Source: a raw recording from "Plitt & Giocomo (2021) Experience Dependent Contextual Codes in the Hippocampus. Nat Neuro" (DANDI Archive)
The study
Head-fixed mice ran along virtual-reality linear tracks whose appearance could be blended between two extremes (morph 0 and morph 1), while neurons of hippocampal CA1 were imaged by two-photon microscopy through an implanted cannula. Rare morph mice were trained largely on the extremes and then tested on the whole range; frequent morph mice saw all morphs equally often. The study asks how prior experience shapes the way CA1 represents position and context.

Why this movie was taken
It is one of many recordings in the collection, not picked for its content, and may be uneventful. Awake male wild-type mouse R6, rare morph group; CA1 pyramidal cell layer, jGCaMP7f in neurons (AAV1-syn), brighter as calcium rises when a neuron fires. No aligned behaviour record, so running, position, licks and rewards are unknown. Left: fluorescence. Right: same field, rise above each pixel's median in this clip divided by local noise; active cells are bright spots, fine speckle is noise. Excerpt of 44.95 s, 140 frames, about 0.32 s apart (5 raw frames averaged each, then smoothed over neighbouring frames, so fast events are blurred). Rigidly aligned; bleaching not corrected. Scale not recorded; orientation may be rotated or mirrored.

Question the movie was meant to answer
Which parts of the field change in calcium signal during the clip, when, and are the changes isolated or shared?

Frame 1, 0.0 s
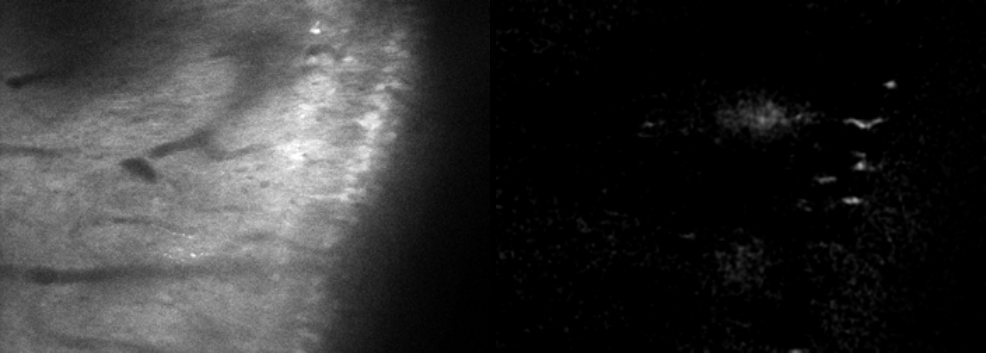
This is hippocampal CA1 in an awake mouse, where pyramidal neurons integrate input along their dendrites and fire from tightly packed somata. In other work many of these cells act as place cells, firing at particular positions, and the study asks how experience with the morphing tracks shapes that code. Each burst lets calcium in, and jGCaMP7f reports it with a rise in tens to hundreds of milliseconds and a slower decay, so brightness follows recent firing rather than single spikes. With no behaviour record, I can ask only which elements are active and whether they act together.

The imaging plane probably cuts the tissue obliquely: compact, soma-sized bright bodies crowd a band along the tissue's edge, while the rest is finely streaked neuropil, presumably dendrites and axons, crossed by blood vessels that look dark because they lack the indicator.

Activity is already sparse and under way. A few compact bodies in or near the cell-rich band are above their median, and a thin, V-shaped element there looks like a calcium-filled dendrite. Further into the neuropil, a diffuse cloud without cell outlines is raised too, perhaps pooled activity of many fine processes or an out-of-focus cell. Most of the field is quiet, and one frame cannot show whether these elements rose together.

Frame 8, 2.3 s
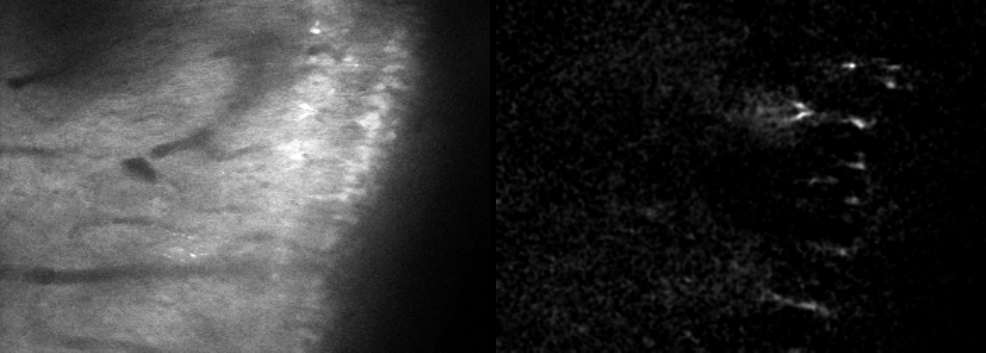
A branching dendrite has filled with calcium: a fork at the band-facing edge of the diffuse cloud emerges by 0.6 s, is strong by 1.3 s and stays bright. Its arms open into the cloud and its stem points toward the V-shaped element in the cell band, which also brightens and becomes more compact. One neuron could explain all three, with soma, apical trunk and out-of-focus branches raised by back-propagating spikes or a dendritic spike. The cloud was raised before the fork, however, and no continuous trunk is visible, so separate cells remain possible. A small axial shift of the tissue could also help explain the V's change of shape.

Elsewhere the timing is staggered. A small spot in the upper band and an oblique process farther down strengthen from about 1.3 s, while one lower compact body fades. This suggests overlapping activity in individual cells rather than one synchronous burst. The neuropil's fine speckle also rises broadly, too weakly to call shared firing.

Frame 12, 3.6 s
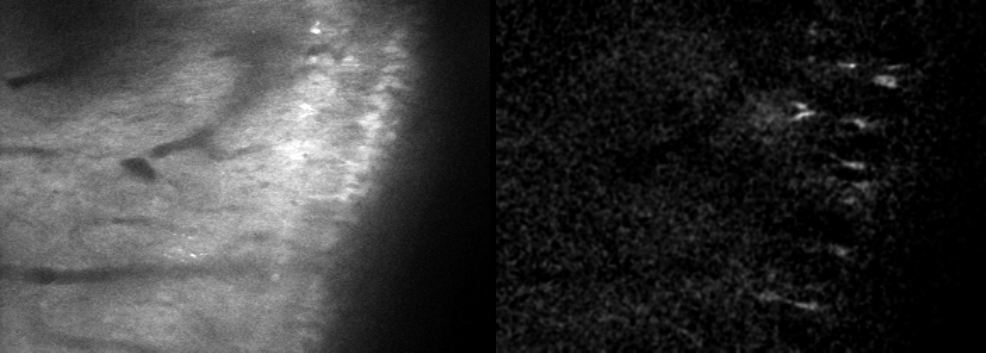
The forked dendrite, its cloud and the compact body in the band (earlier the V) now decline together, as expected when firing slows and calcium is pumped out while jGCaMP7f releases what it bound. A faint trail bridges fork and body, clearest up to about 2.9 s. Shared decay plus this link strengthens the case for one pyramidal neuron, with its soma in the band and its apical tree branching into the neuropil, although crossing processes are not excluded.

Other cells follow their own courses. Just below, a band element grows a tapered tail toward the neuropil, strongest around 2.9–3.2 s, probably a soma filling its proximal apical dendrite. Near the top of the band, a body at the outer edge swells to soma size by 3.6 s, while the small spot beside it and the oblique process lower down fade. Activity is thus handed between cells without a common onset. The broad neuropil signal keeps climbing to 3.6 s, but brightness has gained about 5% since the start, similarly in most neuropil, the cell band and the unlabelled vessels, so a field-wide brightness or focus change explains it at least as well as shared input.

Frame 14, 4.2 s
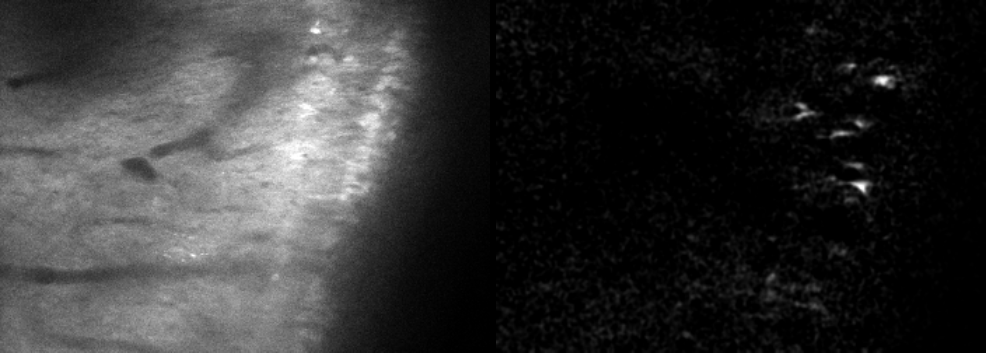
Two more elements in the cell band start filling with calcium at about the same time. A wedge-shaped one in mid-band goes from barely raised to among the brightest by 4.2 s, and a thin process pointing into the neuropil appears beside the fading body once linked to the fork. The wedge is probably a soma with part of its proximal dendrite. Both emerge by 3.9 s, so a shared input is possible, but temporal smoothing could make separate onsets look simultaneous. The outer-edge body near the top keeps brightening, consistent with continued firing.

Meanwhile the broad neuropil signal drops, and the lower compact body and oblique process fade. This opposite change argues against a uniform brightness shift driving the band's rise. The drop itself is only about 2–4% and is as large over the unlabelled vessels as in the neuropil, so a brightness or focus change is at least as likely as withdrawal of common input. The cloud keeps falling relative to its surroundings while the fork holds some of its signal, so it may partly be pooled neuropil rather than that neuron's branches alone.

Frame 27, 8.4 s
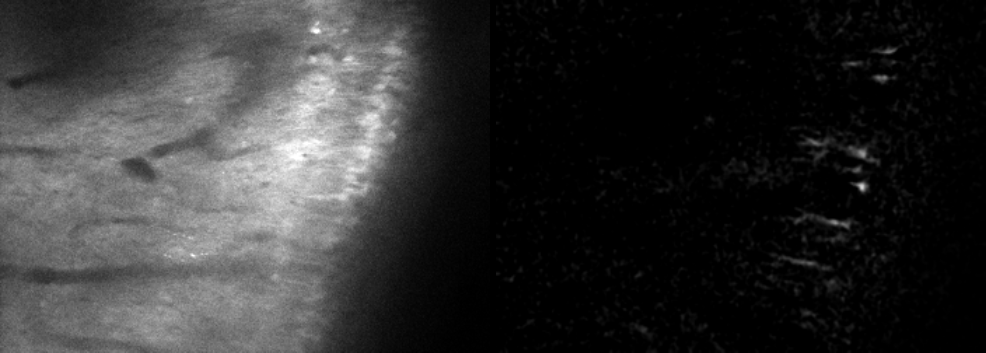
Active cells in the band are being replaced by others. The wedge-shaped neuron and the outer-edge body stay strong to about 5.5 s, then dim gradually but remain raised at 8.4 s. That is longer than jGCaMP7f's decay after a brief burst would suggest, so firing probably continued at a falling rate. The fork is nearly gone by 6.5 s, as is most of the thin process, which peaked near 4.9 s. Because the fork outlasts the body it was linked to, and thin dendrites usually clear calcium faster than somata, the single-neuron reading is weaker.

By 6.5 s a curved element lights up near the top of the band, and a long, tapered one below the wedge, probably a soma with its apical dendrite, brightens to about 7.1–7.8 s. Fine processes near mid-band follow, then a compact body beside them and a lower process by 8.4 s. These staggered onsets favour separate cells; place-cell sequences could do this, but position is unknown. Lower neuropil mostly quiets, apart from a brief flicker.

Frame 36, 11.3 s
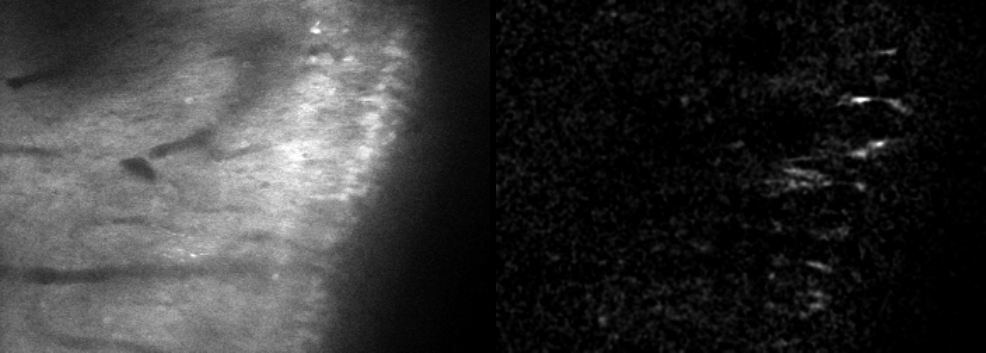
The handover between neurons continues, and it now also happens between immediate neighbours. The compact mid-band body brightens to about 9.4–9.7 s. A thin, straight process in the neuropil beside it follows the same course, so it may be that cell's dendrite, though no clear join is visible. As both dim, a second body on the outer side of the first emerges around 10.3 s and outshines it by 11.0 s. Separate onsets favour two cells, although a small axial shift could move signal between adjoining parts of one.

Higher in the band, a faint spot grows from about 9.1 s, then brightens steeply after 10.3 s and joins an arched tail toward the outer edge, probably a soma and process loading as firing intensifies. Parallel fine processes below the straight one rise over the same period, so some recruitment overlaps. The tapered neuron and the wedge decay; the lower process peaks near 9.1–9.4 s and then fades. Broader speckle late on is too weak to show shared firing.

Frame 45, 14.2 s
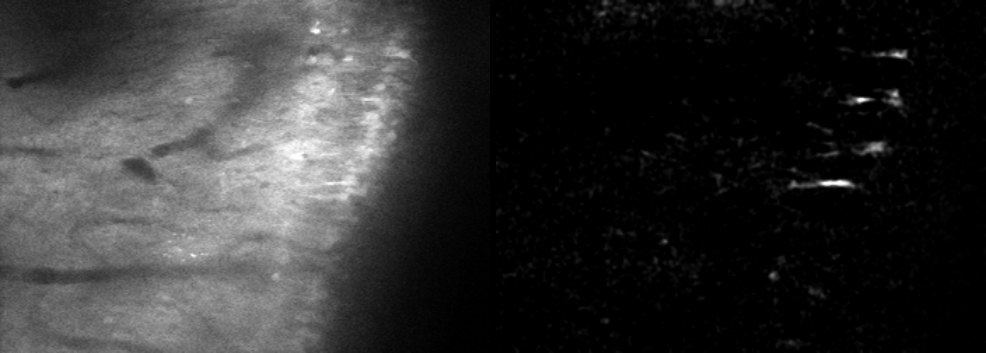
A new neuron is recruited strongly while its neighbours stay active, so activity in the band now overlaps rather than simply passing from cell to cell. At the lower end of mid-band, a thin, straight process shows by 12.3 s, brightens steeply by 12.9 s and thickens through 14.2 s, standing out in the fluorescence too. This is probably a proximal apical dendrite, perhaps with its soma, loading during sustained firing. The parallel fine processes beside it fade, so they probably belong to other cells, or slipped slightly out of focus.

Near the top of the band, a tapered element strengthens more gradually. Below it, the arched tail broadens into a soma-sized body by 13.3 s while the bright spot holds, then eases. My earlier reading may be reversed: the outer end could be the soma and the spot its dendrite, or they are two cells. The mid-band pair dims and becomes more diffuse. These different courses argue against one synchronous burst; the lower band mostly quiets.

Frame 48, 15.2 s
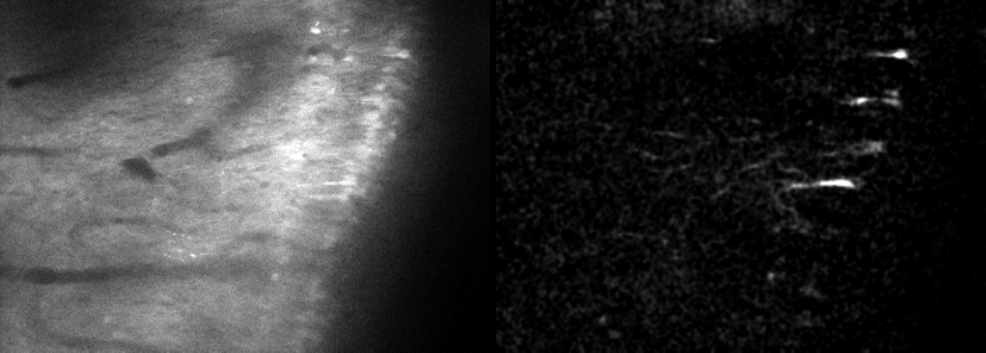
The strongly active neuron at the lower end of mid-band now seems to be filling its dendritic tree. Its outer end stays brightest and thickest, fitting a soma or proximal trunk. From about 14.6 s, fine branches emerge around its neuropil-facing tip: by 15.2 s one curves from near the tip down toward the lower band, and others run obliquely into the neuropil on the upper side. The trunk brightened about two seconds earlier, so sustained firing may be driving back-propagating spikes into thinner branches, or synaptic input may be triggering local dendritic spikes. Not every segment visibly joins the trunk, and some could be dendrites or axons of other cells. Neuropil speckle rises at the same time, so broad weak input or a slight focal shift may also help reveal them.

Near the top of the band, the tapered neuron brightens, most at its outer, soma-like end. The bright spot and its outer partner persist, while the mid-band pair keeps fading, so the cells still follow separate courses.

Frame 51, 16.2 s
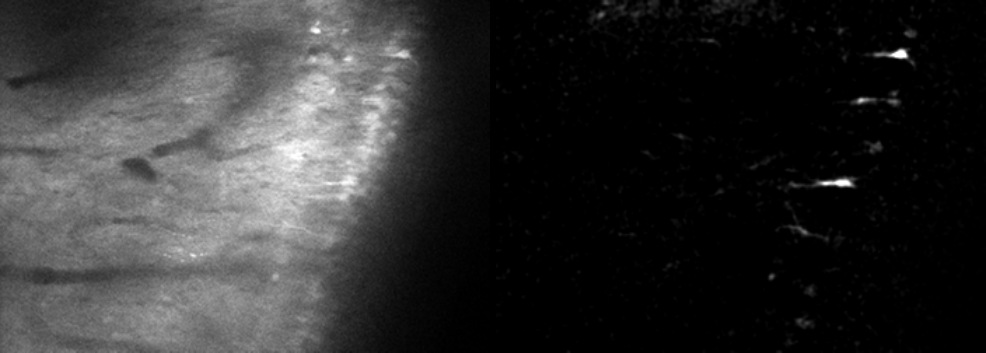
A few neurons keep their calcium while the fainter signal around them falls. The drop from 15.2 to 16.2 s is about 4–5% and nearly equal in the neuropil, the dim tissue and the unlabelled vessels, slightly less in the band, so a field-wide brightness or focus change fits it at least as well as waning common input.

In the strongly active mid-band neuron, the outer, soma-like end holds its calcium while the neuropil-facing tip and most nearby fine branches dim. Thin dendrites clear calcium faster than thick compartments, and back-propagating spikes may now reach them less well, but the field-wide drop hides weak branches too.

One process goes the other way: below this neuron, an oblique neurite running toward the lower band sharpens from 15.5 s and is distinct by 16.2 s, still met by the curved branch. The curved branch I assigned to the mid-band neuron may therefore belong to another cell's dendrite.

The tapered neuron near the top stays strongly active, the bright spot and its partner ease, and the mid-band pair keeps decaying. A lower-band body rises weakly.

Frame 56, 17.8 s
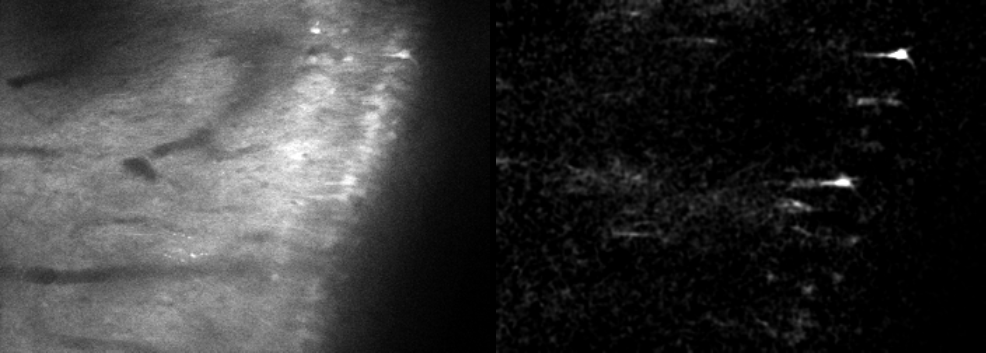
Neuropil activity returns, but unevenly. A diffuse rise starts around 16.8 s and gathers by 17.8 s into a cloud deep in mid-field, with a weaker swath reaching toward the strongly active mid-band neuron. Many fine processes sharing renewed input could produce this; the swath's alignment with that neuron also allows for its out-of-focus apical branches, though no continuous trunk joins them.

Just below that neuron, a short process emerges by 16.8 s and strengthens through 17.8 s, while the oblique neurite beneath it fades, along with the curved branch. Activity may be passing between neighbouring cells, but a slight axial shift could swap one dendrite for another, especially as the background rises too. A thin, separate process also sharpens farther into the neuropil.

The tapered neuron near the top stays strongly active, and a fine process is now clear at its outer, soma-like end, probably a basal dendrite. The mid-band soma also holds its calcium, while the bright spot and its partner keep decaying.

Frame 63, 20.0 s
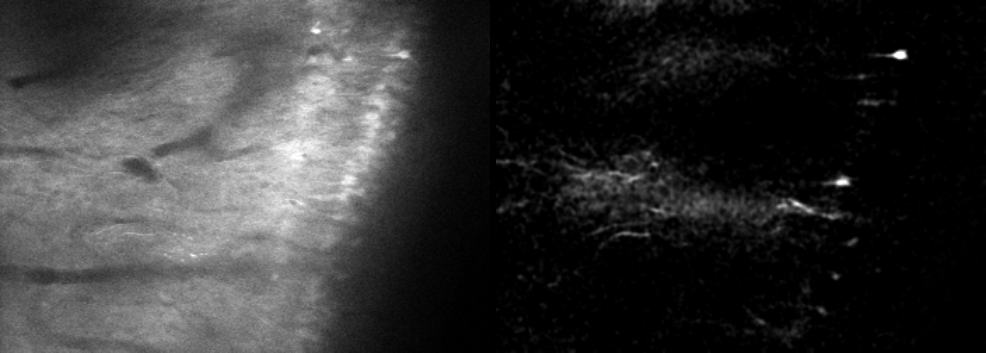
A spatially confined column of neuropil is filling with calcium while most of the field quiets. The mid-field cloud dips slightly until 18.8 s, then rises steeply. Fine branches emerge within its deep part from 19.4 s and become a tangled arbor by 20.0 s. Over the same period, the short process below the mid-band neuron grows into a bright fork with a stem reaching toward the cell band. The swath joins fork and arbor, so one pyramidal neuron's apical tree, partly out of focus, could explain both, filled by back-propagating spikes or dendritic spikes. Pooled input to many neighbouring cells remains possible.

The mid-band neuron's trunk dims meanwhile, leaving a shrinking somatic signal, so my suggestion that the swath was its apical branches looks less likely. The tapered neuron likewise keeps a bright soma as its basal process fades.

A second diffuse cloud appears in the upper neuropil from 19.7 s, with no clear parent cell. Shared late input could link the clouds, though a slight axial shift may contribute.

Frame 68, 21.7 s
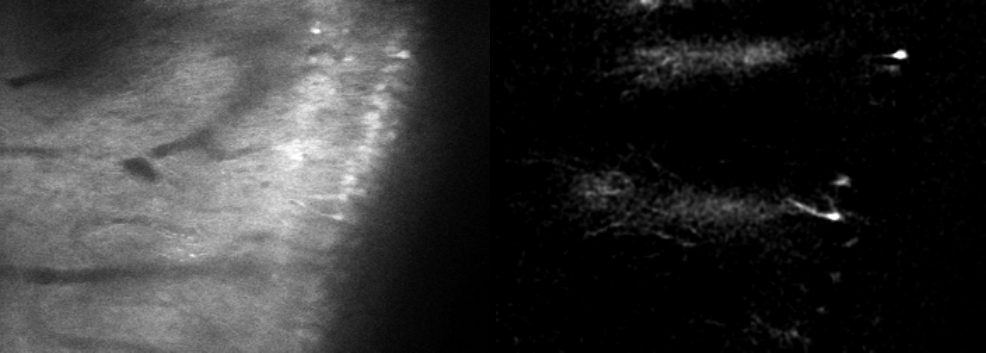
The forked neuron's activity now centres on its cell body. A compact, soma-like swelling at the band end of its stem brightens from 20.7 s and rivals the brightest cells by 21.7 s, while the deep arbor peaks around 20.0–20.4 s and thins. This strengthens the one-pyramidal-neuron reading for stem and swath. Dendritic spikes might have preceded somatic firing, but thin branches also load and clear calcium faster than a soma, and a slight axial shift could bring the soma into focus. The adjacent mid-band soma keeps fading, so the two remain distinct despite a faint bridge.

The upper cloud strengthens steadily into a tapering column, with fine branches at its deep end and its brightest part moving toward the band by 21.3 s. It lines up with the still-bright tapered neuron, a possible parent I missed. That soma was active seconds earlier, however, so dendritic recruitment would have to be late, or the cloud belongs to other cells. The quiet neuropil between the columns argues against field-wide activation.

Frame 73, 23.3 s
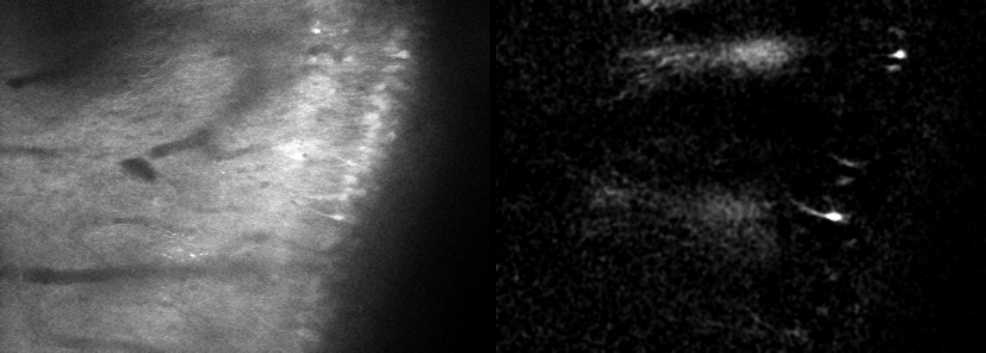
Both neuropil columns now lose calcium from their deep ends first, as expected if thin distal branches clear it faster than thicker proximal dendrites. In the upper column, deep branches peak around 22.3 s and then fade, while the diffuse band-facing part keeps brightening to about 23.0–23.3 s and becomes more compact. Because that part still gains signal, clearance alone is not enough: proximal dendrites were probably still loading, or a second input arrived there.

The tapered soma slowly loses calcium over the same seconds, but a small body just beneath it appears by 21.3–21.7 s and peaks near 22.3 s, together with the column's deep branches. That makes it another possible parent, although no trunk crosses the dark gap.

The forked neuron keeps a bright soma and stem as its deep arbor dissolves, and its soma is still gaining calcium, so it was probably still firing. Just above the still-fading mid-band soma, a thin process appears by 22.3 s and strengthens, probably a neighbouring cell. The widespread weak rise by 23.3 s could be light common input or a slight focal shift.

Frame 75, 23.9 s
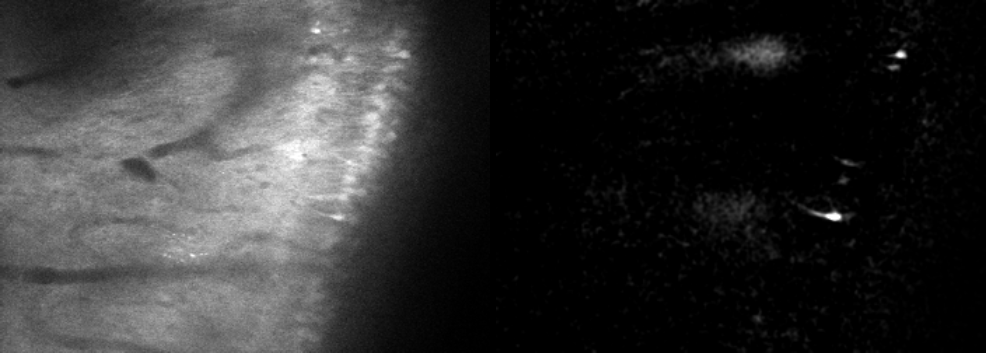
The most active somata keep their calcium while both neuropil columns lose theirs. The upper column's deep branches fall furthest, well beyond the field as a whole, and its compact band-facing part has also stopped gaining signal and declines, so its late loading has probably ended and clearance now dominates there.

The broad weak rise of 23.3 s also vanishes by 23.9 s. That fall is about 3–4% and equal in the neuropil, the dim tissue and the unlabelled vessels, as in the drop near 16.2 s, so a brightness or focus change could produce it without any wave of common input. Once it is discounted, the small body beneath the tapered neuron barely changes, so its course here neither supports nor weakens it as the column's parent.

The forked neuron's soma and stem remain strong, with the soma signal still creeping upward, which fits continued firing better than slow somatic clearance. The thin process above the mid-band soma eases slightly, and no new cell is clearly recruited.

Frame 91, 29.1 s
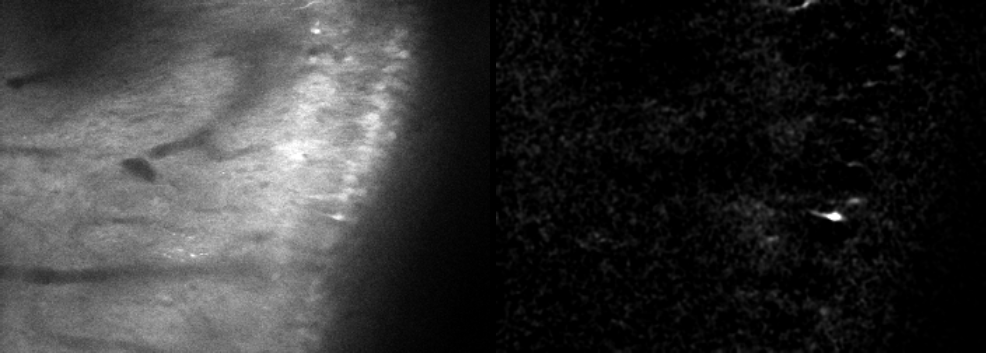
Most of the active ensemble winds down while the forked neuron fires on. The upper column's deep end first reloads briefly: fine branches brighten around 24.9–25.5 s and spread toward mid-field while its band-facing part keeps dimming, so fresh distal input, to this or neighbouring cells, probably arrived. The column, the tapered neuron and the small body beneath it then fade gradually to about 29 s, which fits parentage without proving it. A field-wide dip of about 4% centred on 27.2 s, equal over the unlabelled vessels, makes this clearing look more abrupt than it is.

The forked soma gains calcium until about 25.9 s, some five seconds after its arbor peaked, and stays near that level as its stem shortens toward it. Simple decay would have dimmed it more, so it probably kept firing.

A curved process near the top edge appears faintly at 27.5 s and is strong by 28.8–29.1 s, evident in fluorescence too, probably a newly active cell's dendrite. A small body beside the forked soma, about where one faded in the first seconds, and faint band processes also emerge. The broad speckle that rises with them is largely the rebound of the whole field, by about 7%.

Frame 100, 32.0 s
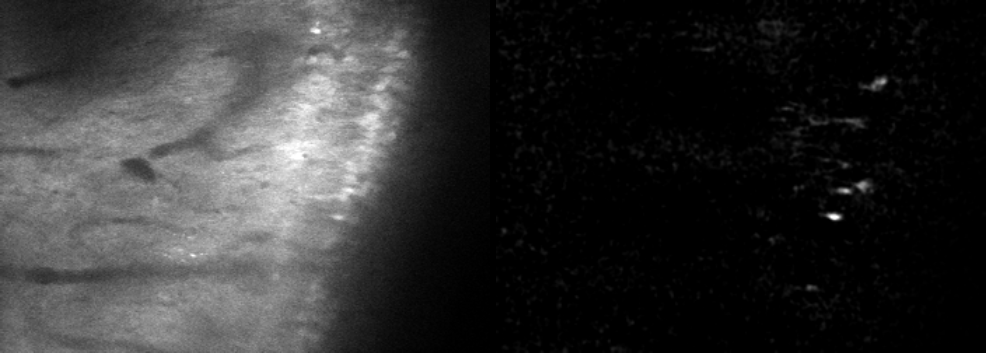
Cells and processes that were active in the first seconds light up again, in similar order, while the forked neuron keeps its bright soma. Two thin, roughly parallel processes in mid-band sharpen by 30.1–30.4 s, overlapping the places of the opening V and of the tailed element below it; the upper persists and the lower breaks up. By 31.4–32.0 s a body high in the outer band and two adjacent bodies just above the forked soma become distinct. The high body overlaps the early outer-edge body, and the outer of the pair sits on the wedge-shaped neuron: the two cells that brightened together near 4–5 s, about 27 s before. They now respond more weakly, and the inner neighbour is new. In other work CA1 place cells fire at particular locations (PMC12483510), so the mouse may have been covering the same stretch of track again, but position is unknown.

The image blurs briefly at 30.7–31.4 s, a sign of tissue movement, so exact onsets there are uncertain; both cells stay raised after sharpness recovers. The broad signal falls by 30.1 s and returns near 31.0 s, over vessels too. The curved process near the top edge is largely gone by 30.1 s, and the forked neuron's stem shortens further.

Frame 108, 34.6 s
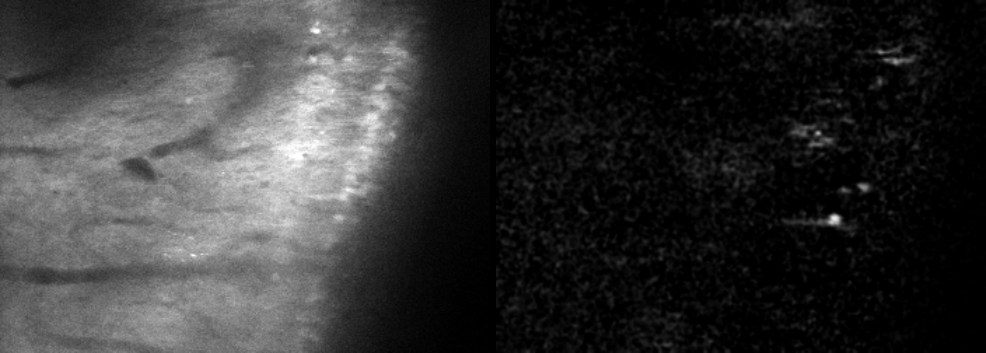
The re-run of early activity continues through the upper and middle band. The body high in the outer band dims from 32.0 s, and just above it a thin process emerges by 33.3 s, becoming two roughly parallel neurites by 34.3 s. The upper one overlaps the curved element that lit up at 6.5 s; the lower probably belongs to another cell.

In mid-band, the upper process shows a fork at its neuropil end, supporting a branching proximal dendrite. It persists to 33.6 s, then gives way to a patch of small spots, much like the cluster of fine processes seen at 7–8 s. Those followed the wedge neuron then, as this patch does now, so the order is partly preserved at an interval of about 27–28 s. Place cells on repeated laps could do this; a slow return of the imaging plane is a weaker alternative, because the wedge neuron rose and decayed both times.

The forked neuron's soma stays bright and looks rounder as a straight neurite appears beside its lower side by 34.6 s. This neurite lies on the long tapered neuron of 6.5–8.4 s rather than on the forked neuron's own stem, so that neighbour has probably begun to fire again. The broad signal rises by about 3–5% over vessels as well as neuropil.

